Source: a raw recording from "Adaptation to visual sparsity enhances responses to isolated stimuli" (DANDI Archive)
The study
The authors image genetically targeted neurons of the motion-vision pathways in the optic lobe of living, head-fixed Drosophila watching light and dark patterns, and ask whether and how these cells adapt to stimulus sparsity, that is, whether contrast changes are rare and isolated or dense. The optic lobe is built of repeating columns serving neighbouring points of the visual field, with ON (brightening) and OFF (darkening) pathways.

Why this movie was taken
It is one of many recordings across cell types, not chosen for what it shows, and may be uneventful. Tm3 neurons (ON-pathway medulla cells) of a 2-7-day-old female express GCaMP6f (brighter = more calcium). Top: fluorescence. Bottom: difference from each pixel's median in the clip (grey none, white brighter, black dimmer). One plane; one minute starting 9.6 min into a 15 min recording; 195 frames, each averaging 4 raw frames, about 0.31 s apart at the stated 13 frames/s (the file also carries a conflicting rate of 3). Background-subtracted and smoothed; no motion or bleaching correction added. Stimuli and their times are not recorded; scale unknown; orientation may be rotated or mirrored. Speckle is photon noise; paired black and white edges may be tissue motion; faint stripes may be stray stimulus light.

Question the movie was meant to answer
Does Tm3 calcium change during visual stimulation, and if so where, when and in which direction?

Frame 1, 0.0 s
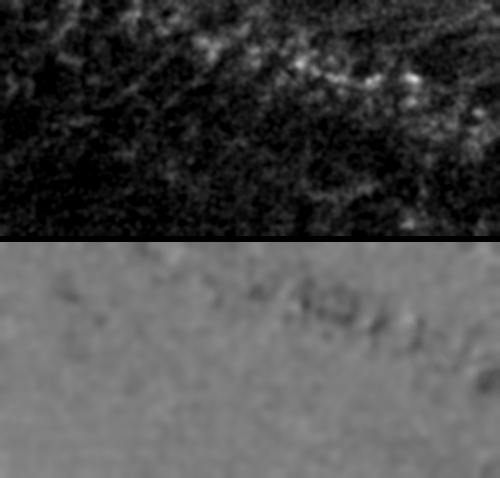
Tm3 neurons are ON-pathway cells that repeat across the medulla, although each one's arbors span several columns (PMC5435463). From other work, they carry signals from the outer medulla through its inner layers to the lobula. Light decrements depolarise photoreceptor-driven L1 cells, which release glutamate; brightening does the reverse, so Tm3 depolarises, calcium enters and cholinergic output rises, including onto the T4 motion detectors. Flies wholly lacking the glutamate-gated chloride channel GluClα lose this ON response, but removing it from Tm3 alone does not, and GABA receptors also contribute (PMC6845231), so relief from direct L1 inhibition is one route among several. The study asks whether such cells change their responses when contrast steps are rare rather than dense. GCaMP6f reports the calcium, but at 0.31 s per frame a fast transient is blurred, and the stimulus is unknown.

Here the Tm3 arbors form a beaded, oblique band of varicosities, probably one medulla layer cut across neighbouring columns, with thin neurites faintly visible beside it. The uneven brightness cannot be read as activity, because it also reflects expression and how much of each arbor lies in the plane.

Most of the field sits at its median calcium. Several clusters along the band, and a patch at its far end, are somewhat below it, so those arbors are probably relatively quiet. Adjacent light and dark edges suggest that slight tissue displacement contributes, and no strong calcium rise is evident yet.

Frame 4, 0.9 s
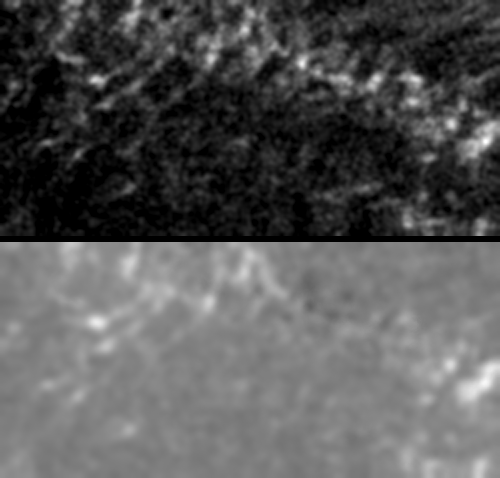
Some Tm3 neurons now load with calcium while their neighbours do not, which suggests a local ON response. By 0.6 s, boutons and fine oblique neurites beside one end of the band rise above their median, and by 0.9 s they are stronger and more branches have joined. The arbors at the band's opposite end stay near or below median until 0.6 s, then brighten sharply within one frame, along with a few outlying varicosities. The central arbors, though bright at rest, barely change, and a few remain slightly low.

The gains follow whole branches and mostly lack paired dark edges, so calcium entry explains them better than sideways slip, although a small focal shift could contribute. Brightening probably reached these columns' receptive fields, relieving L1's glutamatergic inhibition and opening voltage-gated calcium channels. The staggered onsets could reflect separate contrast steps or a moving edge; without stimulus times, neither can be chosen.

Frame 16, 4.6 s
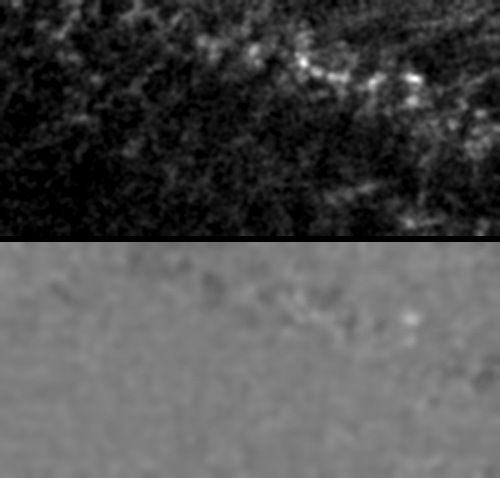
Tm3 calcium now travels along the layer, activating neighbouring columns in sequence. The 0.9 s response has mostly subsided by 1.5 s, apart from a few boutons. A second rise at 2.2 s engages the band's end near the oblique neurites, with a weaker, separate group beyond the centre. The stronger zone then shifts toward the centre through 2.8, 3.4 and 4.0 s, its trailing arbors fading as new ones load. By 4.6 s most arbors are at or slightly below median, leaving a few mildly elevated boutons.

Because medulla columns map visual space, a bright edge or bar crossing their receptive fields would probably produce this sequence, depolarising each column briefly. This strengthens the moving-stimulus reading here, though successive local flashes remain possible; the 0.9 s episode stays unresolved. Tissue slip poorly explains an advancing rise with decay behind it. The trailing dips could mean renewed L1 inhibition, or simply a median raised by other responses.

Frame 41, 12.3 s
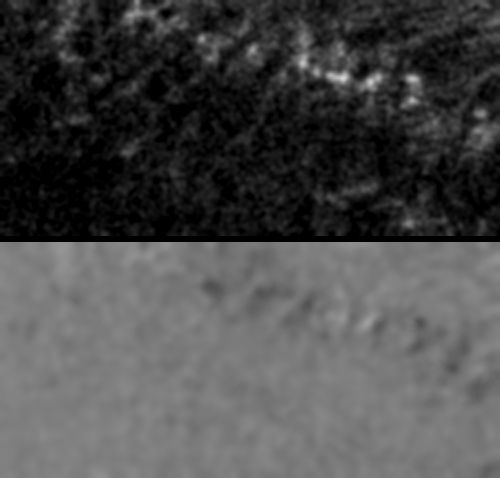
Tm3 columns keep responding in brief, spatially selective episodes, separated by a long shared trough. By 5.2 s the end of the band opposite the oblique neurites, varicosities beyond it and a group on the other side of the centre load together, peaking within one frame. As that end fades at 5.8 s, outlying arbors near the oblique neurites rise, followed by a central group at 6.2 s and another beyond the centre at 7.1 s.

From 7.7 to 10.2 s nearly all arbors, the outlying ones included, sit below median. A dip this wide and steady probably shows calcium settling to its resting floor, below a median raised by responses; sustained darkening could look the same, and slip alone would not.

At 10.8 s the centre loads first, then at 11.1 s the far end peaks while the centre fades, and neurites in a separate strip away from the band brighten too. That strip is probably another Tm3 arbor layer, so depolarisation may be reaching more than one output level, though it could belong to different cells. The 5.2 to 7.1 s sequence is too scattered for one simple sweep and fits separate local flashes or a patterned stimulus. The lag of about 0.3 s at 11.1 s could be a fast moving edge or columns with different delays. By 12.3 s the calcium has been cleared.

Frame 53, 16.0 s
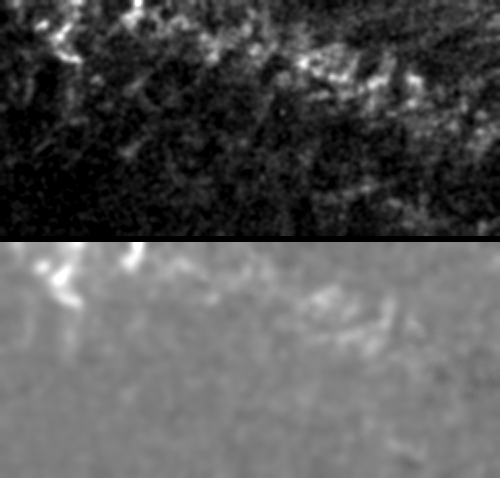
After about three quiet seconds, Tm3 neurons give a sharp calcium response, as intense locally as the one at 2.5 s but centred on outlying arbors rather than the bright band. From 12.3 to 15.4 s no column clearly activates, and band boutons stay below median much as they did at 8 to 10 s. At 15.7 s a short stretch of the band on the outlying side rises first. By 16.0 s, within a single 0.3 s frame, an outlying hooked arbor and a neighbouring branch brighten sharply, faint processes extending from them fill in, and central band arbors rise more weakly. The band's far end remains at or below median.

The hooked arbor was already faintly visible with the same shape, and the band keeps its outline, so calcium entry explains the rise better than a new structure drifting into focus. Probably a bright feature reached these columns. The jump is too fast here to separate a moving edge from a flash. The preceding lull might have left the pathway more responsive, but a better-placed stimulus would do the same. The steady dips before it fit a calcium floor below an activity-raised median better than active inhibition.

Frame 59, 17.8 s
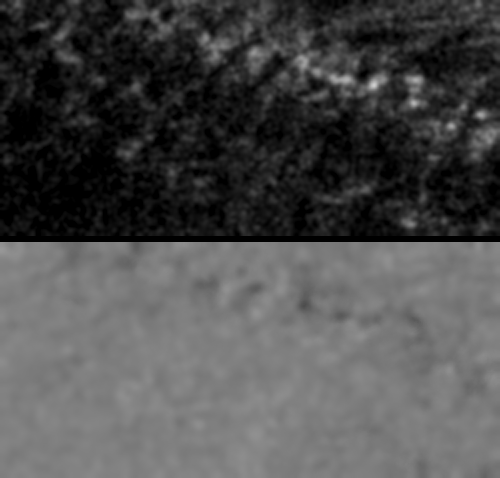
Tm3 neurons clear the strong calcium load quickly, so the input that drove it was probably brief. The outlying hooked arbor and its neighbour are still high at 16.3 s, lose most of their signal by 16.6 s, and sit at or slightly below median by 17.8 s. Calcium channels probably closed as the cells repolarised, leaving pumps and buffers to remove the calcium. The drop is close to GCaMP6f's own decay, so true calcium may have fallen sooner.

The columns do not relax together. Central arbors fall below median by 16.6 s while the band's far end rises modestly, then the centre recovers weakly at 16.9 and 17.2 s. By 17.5 s the faint elevation lies nearer the hooked arbor. Further local ON input could explain this, but the changes are small and paired edges suggest some slip, so a travelling response is not established. The central dips at 17.8 s carry the same ambiguity between inhibition, a raised median and movement.

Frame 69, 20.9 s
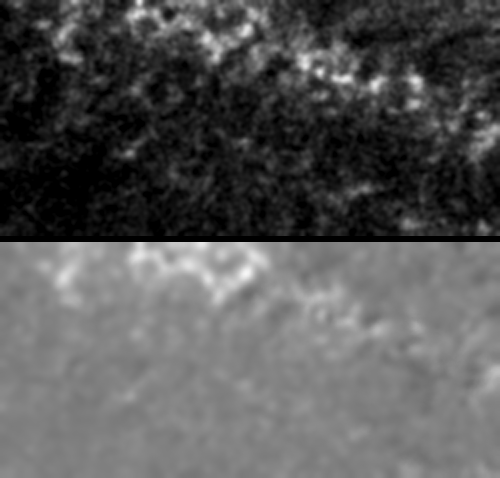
Tm3 activity moves between the band's two ends, then spreads from the outlying arbors into the adjoining stretch of the layer. A brief response crosses the centre and far half at 18.2 s and is gone by 18.5 s. A short branch near the hooked arbor rises by 18.8 s, and the band's far end loads repeatedly from 19.1 to 19.7 s. As it fades the hook takes over, loading at 19.7 s and peaking with that branch at 20.0 s, while some central boutons dip. A branching network between hook and centre begins to rise from 20.0 s. By 20.9 s this network dominates, with a central rise beside it, and the hook is still about two-thirds of its peak.

The spread from hook to network could reflect bright motion crossing neighbouring receptive fields, although sequential flashes would also fit, and the far-end response just beforehand needs another input or a wider stimulus. Slight dark edges show some slip, but movement alone poorly explains the ordered rise. The hook's second strong response about 4 s after the first shows these arbors remain responsive; adaptation cannot be judged without matched stimuli.

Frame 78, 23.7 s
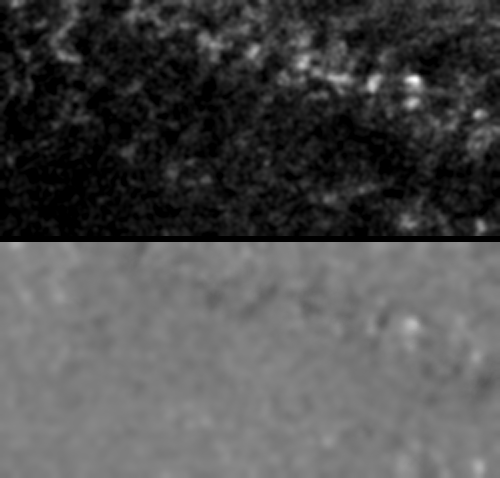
Tm3 calcium retreats toward the outlying arbors before clearing, so the handover did not continue as a simple sweep into the centre. At 21.5 s the network branches nearest the hook reach their peak, while those nearer the centre have already weakened and several central arbors return to or below median. By 21.8 s only the hook-facing end is strongly elevated, and it fades through 22.2 and 22.8 s.

This reversal weakens my single-sweep reading at 20.9 s: a feature moving back, separate local flashes, or columns with different response times would fit better. The fast fall suggests that depolarisation ended and calcium was cleared.

The hook keeps a weak elevation until about 22.8 s, and by 23.7 s most columns are near or slightly below median. A bouton pair toward the band's far end stays modestly raised from 21.5 s onward, perhaps from continued local input, though nearby dark edges allow tissue slip or a focal change.

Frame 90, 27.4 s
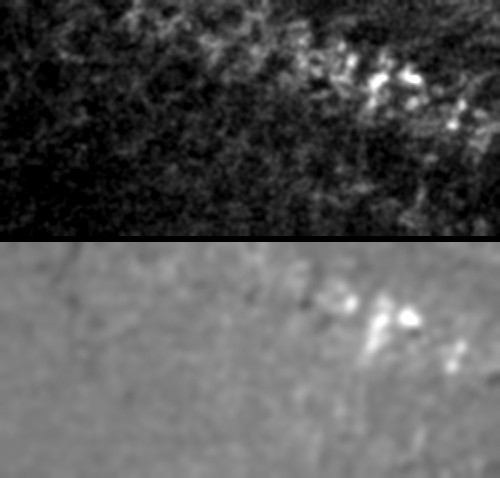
Tm3 neurons fire two separate local responses here, with a shift of the imaged plane between them. At 24.0 s central arbors rise sharply in one frame, a faint oblique neurite leading away from them lights up, and the far end rises more weakly. The load is already falling at 24.3 s, mostly gone by 24.6 s and near baseline at 25.5 s, so the ON drive was probably brief.

From 25.8 s the central arbors darken, but the boutons also change their arrangement: familiar ones dim while others appear beside them and the upper bouton of the persistent pair brightens. A layer that changes its outline as it dims has probably moved in focus, so the trough at 26.2 and 26.8 s is not good evidence of renewed inhibition, and that bouton's persistence is not good evidence of independent activity.

By 27.4 s activity appears nearer the far end: an elongated arbor, the upper bouton and another small cluster rise strongly within one frame, the centre only weakly. This jump stands well above the shifted plane's level, so calcium entry is likely. The gap of more than three seconds argues against one fast sweep between the two groups.

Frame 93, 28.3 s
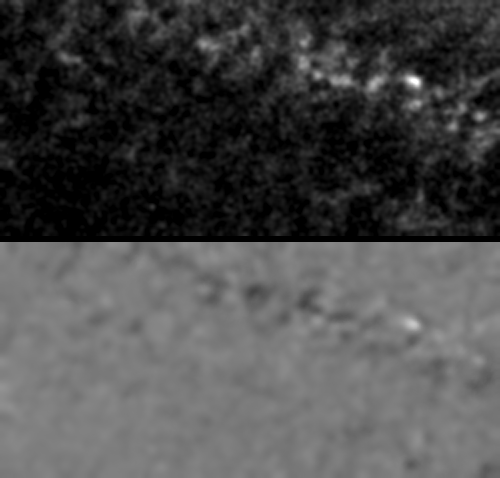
Tm3 neurons near the band's far end clear their calcium at once, and no neighbouring column takes over, so this ON input was probably brief and local. The elongated arbor loses most of its signal by 27.7 s and is near median by 28.0 s. The small cluster beyond it fades slightly later, mostly gone by 28.3 s. Such a fall is about as fast as GCaMP6f allows, fitting repolarisation as a transient drive ends.

Central arbors slip below median from 27.7 s and are more widely low at 28.3 s, close to where they stood just before the response. The boutons still show the altered arrangement that began at 25.8 s, so a displaced focal plane explains this dip better than renewed inhibition.

The upper bouton also dims, yet stays raised with a dark edge beside it. Displacement probably accounts for that residue, whereas its transient rise and fall is good evidence of calcium.

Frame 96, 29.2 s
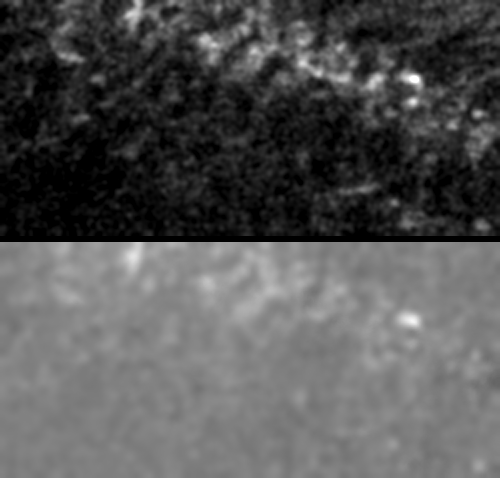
Tm3 columns pass from a dip to a broad, modest calcium rise, so ON drive probably reaches many columns at once. At 28.6 s central boutons are still below median, but faint processes beside them are already rising. By 28.9 s most dips have shrunk and a weak elevation spreads from the centre toward the outlying arbors. By 29.2 s the central network is raised, a short outlying branch brightens sharply, and the hooked arbor rises more weakly.

The order hints at outward spread, but the overlap also fits a larger bright stimulus with uneven column strengths.

The familiar arrangement of central boutons returns over the same second, so much of the recovery from the dip is probably the layer coming back into focus. The short branch and hooked arbor lie away from the shifted stretch and rise far above median, and are the safer evidence of calcium entry. The upper far-end bouton stays high as its dark edge fades; with the plane still settling, that cannot be assigned to activity alone.

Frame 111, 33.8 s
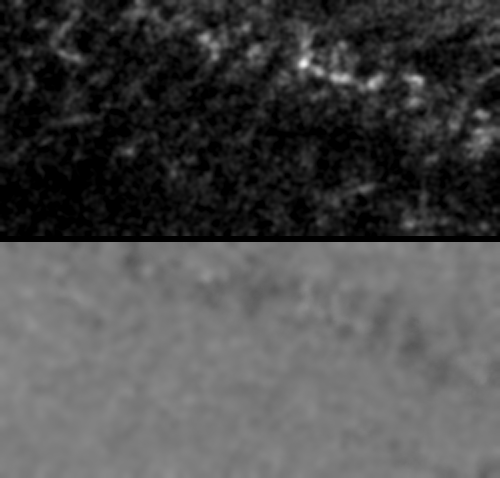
Tm3 columns respond in two successive patterns here, then fall into a shared trough. The 29.2 s rise has largely gone by 30.2 s, when light and dark edges along the central band suggest slip. From 30.8 to 31.1 s the centre and far end load strongly together, too broadly for slip, so a larger bright stimulus probably drove many columns. By 31.4 s calcium remains clearly high only in a central core.

As that core falls toward median, arbors on its hook side rise from 31.7 s, the far half joins at 32.0 s, and small outlying varicosities follow at 32.3 s. Different columns are therefore driven about a second later, as a changing light-dark pattern or outward motion could do. By 33.2 s a weak elevation persists only toward the hooked arbor.

At 33.8 s many band arbors sit below median with few bright partners. The depth matches the quiet level at 8 to 10 and 12 to 15 s, so calcium has probably returned to its floor; renewed inhibition would need a deeper fall. The upper far-end bouton has joined this dip, so its long elevation was not permanent.

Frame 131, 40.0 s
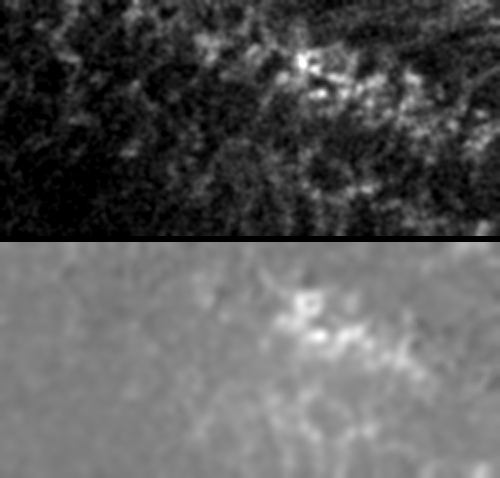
Tm3 neurons end about six seconds of mostly low activity with the broadest calcium rise so far, so ON drive probably reaches many columns together. From 34.8 to 36.9 s the central band shows only thin raised strips beside dark ones, better explained by slip than by a response. At 37.2 s a central group on the hook side fires once, moderately and for one frame, while boutons beyond it stay low. By 37.8 and 39.1 s several boutons sit below median, most clearly the upper far-end one, as a low calcium floor, slight defocus or sustained inhibition could each produce.

The central arbors begin to load at 39.7 s and surge by 40.0 s, and fine processes in the separate strip brighten more weakly around unlabelled gaps, probably larger profiles or cell bodies lacking GCaMP. Joint activation of both strips supports the 11.1 s idea that depolarisation reaches more than one arbor level. The hooked arbor and the band's extreme end change little, so the drive is not uniform.

Familiar boutons persist in their usual arrangement while fainter ones are added, which favours calcium entry over a focal shift.

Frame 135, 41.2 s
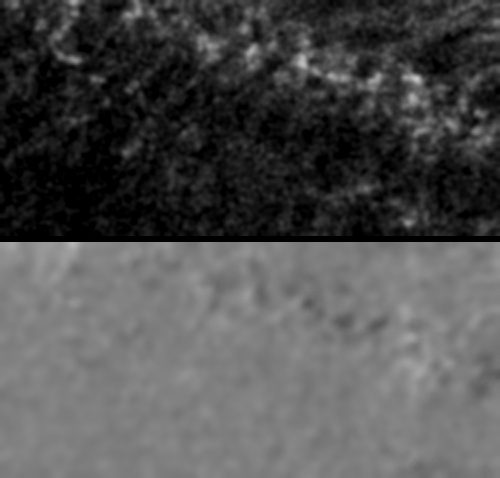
Tm3 activity shifts from the central columns to the outlying arbors, then clears from both within about a second, so each ON drive was probably brief. By 40.3 s the centre has lost nearly half of its load, while the hooked arbor and its neighbour, nearly silent at 40.0 s, brighten sharply. They stay high at 40.6 s and are mostly spent by 40.9 s, when only a weak rise remains between them and the centre. That late middle rise argues weakly against one simple sweep outward; separate flashes or columns with different delays would also fit.

The separate strip fades alongside the centre, near median by 40.6 s, which supports shared drive to both layers. Its outline around an unlabelled gap stays faintly visible while dimming, so calcium clearance probably accounts for most of the change, though paired edges at 40.3 s show some slip.

By 41.2 s central boutons dip below median again, near their usual quiet level, beside a weak rise short of the far end.

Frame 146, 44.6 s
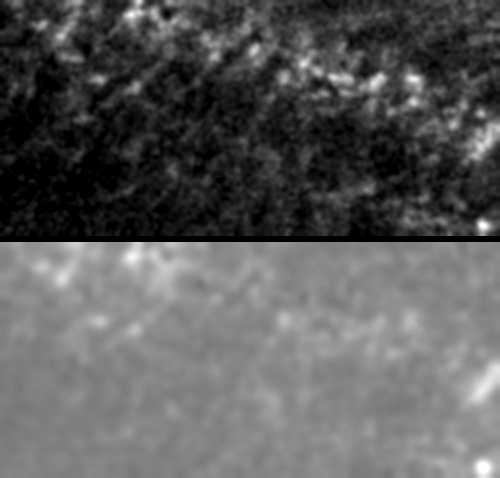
Tm3 columns move from a lull into a staggered, widespread calcium rise that reaches both ends of the band. A small central group fires briefly at 41.8 s while far-end arbors dip, then relaxes by 42.5 s, when paired edges point to slip.

From 43.1 s a weak elevation spreads through the centre, and a thin process faintly joins the far half of the band to detached arbors, one of which brightens. That link tentatively supports those arbors being another level of the same cells. The far-end arbor peaks locally at 43.4 s, and the central load grows and shifts toward the hook by 44.0 s. At 44.3 s it passes on to the network nearest the hook and to the oblique neurites and boutons beside it, which light up sharply along their length as the core weakens. By 44.6 s the hook's group rises further while the extreme far end and one detached varicosity surge.

The 43.4 to 44.3 s shift from centre to hook side is an ordered sequence that motion could produce. Opposite ends loading together at 44.6 s fits a patterned or multi-part ON stimulus better than one edge. The varicosity may have partly come into focus, and the diffuse lift could include stray light.

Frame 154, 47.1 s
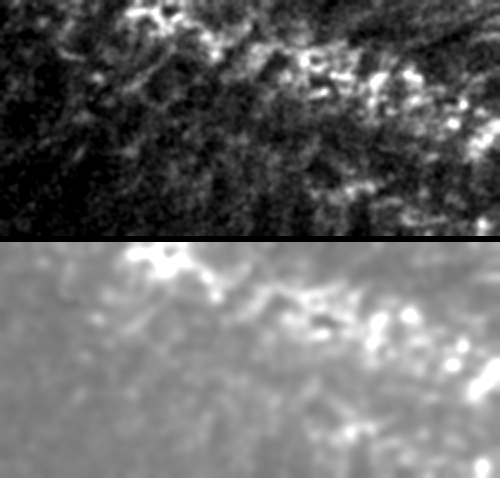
Tm3 columns give a large far-side response, then load almost the whole band at once, in by far the broadest rise so far. At 45.2 s the extreme far end reaches its highest calcium so far, two boutons just short of it and the far half load with it, and the detached varicosity is at its peak, while the hook's group is already fading. The far end has lost most of this by 45.8 s, leaving mainly two raised boutons short of it. At 46.2 s the network between hook and centre rises with the far half; by 46.8 s much of it has dropped while the hook-facing branches and central core rise. At 47.1 s these all surge together over about twice the area of the 45.2 s response and three times that at 40.0 s, but the hooked arbor stays near median.

A larger bright stimulus probably drove many columns together. The separate strip joins again, supporting shared drive to two arbor levels. The detached varicosity roughly waxes and wanes with the far end, so calcium explains it better than the focal shift I suggested at 44.6 s.

Stray light or out-of-focus arbors may add to the diffuse lift, and a dark slit in the core suggests some slip.

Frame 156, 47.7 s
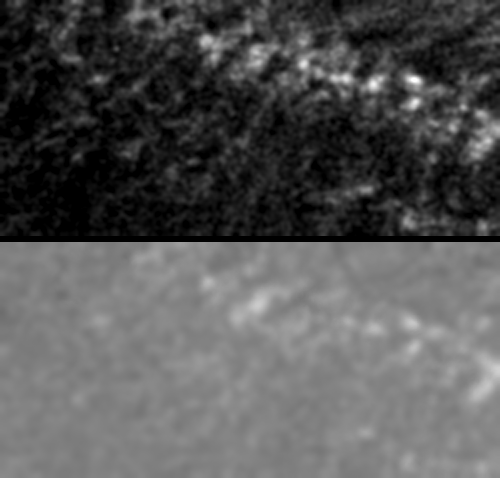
Tm3 columns clear most of their shared calcium load within about 0.6 s, so the drive at 47.1 s was probably brief rather than a sustained depolarisation. By 47.4 s the hook-facing branches and the separate strip have each lost about half of their excess, the central core only about a quarter; by 47.7 s all three are down to a small fraction. The parallel loss in strip and band again supports shared drive to two arbor levels.

Two sites lag. A short oblique arbor between the hook-facing branches and the core brightens further at 47.4 s, and the extreme far end stays strongly loaded; by 47.7 s the arbor has faded to a weak elevation and the far end to less than half of its load, alongside a few far-half boutons. These columns were probably driven slightly later or longer, although slip could have sharpened the oblique arbor.

The diffuse lift also vanishes, so out-of-focus arbors or stray light may have inflated the 47.1 s peak. Arbors settle slightly above median without the clear dips that followed several earlier responses, so some drive probably continues across the layer.

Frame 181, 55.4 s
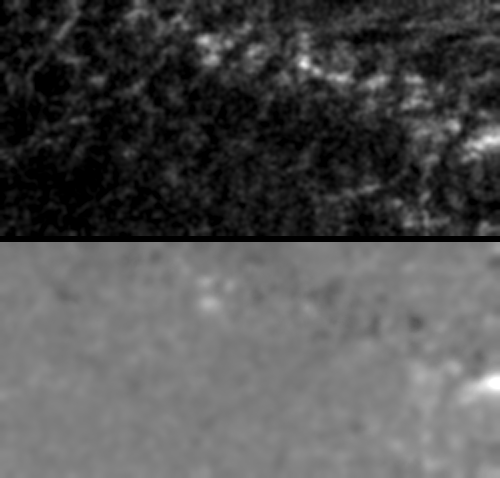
Tm3 columns fire a run of strong responses here, first at the far end, then twice in the centre. Calcium falls to near median by 48.0 s, so the clearance at 47.7 s was a gap between responses. By 48.9 s the extreme far end and two boutons just short of it are heavily loaded, close to their 45.2 s peak, and by 49.2 s the centre and far half have joined more weakly. By 50.2 s the two boutons have largely cleared while the extreme arbor remains high, suggesting longer or repeated drive there. At 50.8 to 51.1 s the central core surges with part of the separate strip, and most columns are near median by 51.7 s.

At 52.9 s arbors on the hook side of the centre rise, and at 53.2 s the core gives one of its largest responses of the minute, including a round bouton with a thin process. Activity then declines there as boutons short of the far end rise at 53.8 to 54.5 s, and at 55.4 s the extreme end brightens alone in a narrow strip. This ordered passage over about two seconds fits a feature moving along the layer, though the extreme end had already flickered at 52.3 to 52.9 s, so separate inputs remain possible.

Several far-half boutons dip from 54.8 s, before the 55.4 s brightening and no deeper than in earlier quiet spells, so they need not mean lateral inhibition.

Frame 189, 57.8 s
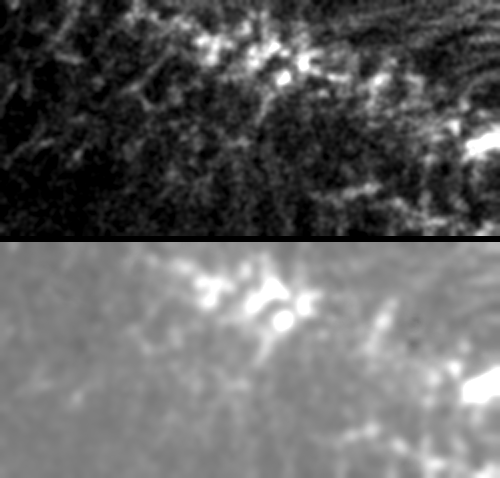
Tm3 columns go from a lull to an intense shared response, probably because a large brightening drives many of them at once. The extreme far end sheds its surge by 56.3 s, while central and far-half boutons stay below median until 56.9 s, about as low as in earlier quiet spells, and only arbors on the hook side rise weakly. The extreme end climbs again from 56.6 s, the core and far half join at 57.2 s, and by 57.5 s most of the band and the separate strip are loading together, again fitting drive to two arbor levels.

The response then sharpens. By 57.8 s the central core and far end surge, while a group of boutons just beyond the core falls to about half, so columns differ in timing or drive. The far end matches its load at 48.9 s, so there is no sign of a lasting loss of responsiveness there, although the stimuli may differ.

A round bouton and a thin process leaving it brighten together, as they did at 53.2 s, consistent with calcium repeatedly filling one cell's branches. The fine streaks beside the band also brighten; they keep the same pattern all minute, so they are probably fixed neurites or tissue gaining spread light rather than stimulus stripes.

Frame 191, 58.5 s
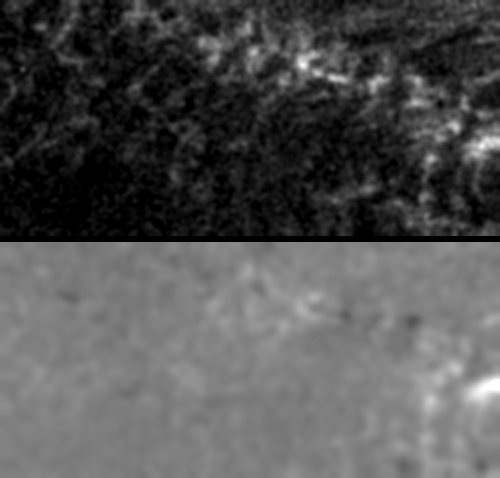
Tm3 columns in the centre clear their large calcium load within about 0.6 s, while those at the far end hold theirs longer. By 58.2 s the central core has lost more than half of its excess, and by 58.5 s only faint elevations remain, with small light-dark pairs suggesting slight slip. This rapid fall fits a brief ON drive followed by repolarisation, limited partly by GCaMP6f's decay.

The round bouton and its process fade together in place, which favours calcium clearance within one cell over a focal change. The separate strip follows the part of the band it lies beside: its stretch below the core drops with the core, while its stretch nearest the far end stays high at 58.2 s and falls only by 58.5 s. Matching of this kind fits columnar cells driving two layers, and is harder to explain by light or focus shared across the field.

The extreme far end stays strongly loaded at 58.2 s and keeps a narrower bright strip at 58.5 s, beside modestly raised boutons. It lagged at 47.4 and 50.2 s too, so these columns may receive longer or later drive, though a larger initial load would also outlast the others. No broad central dip has followed yet, so strong renewed inhibition is not evident.

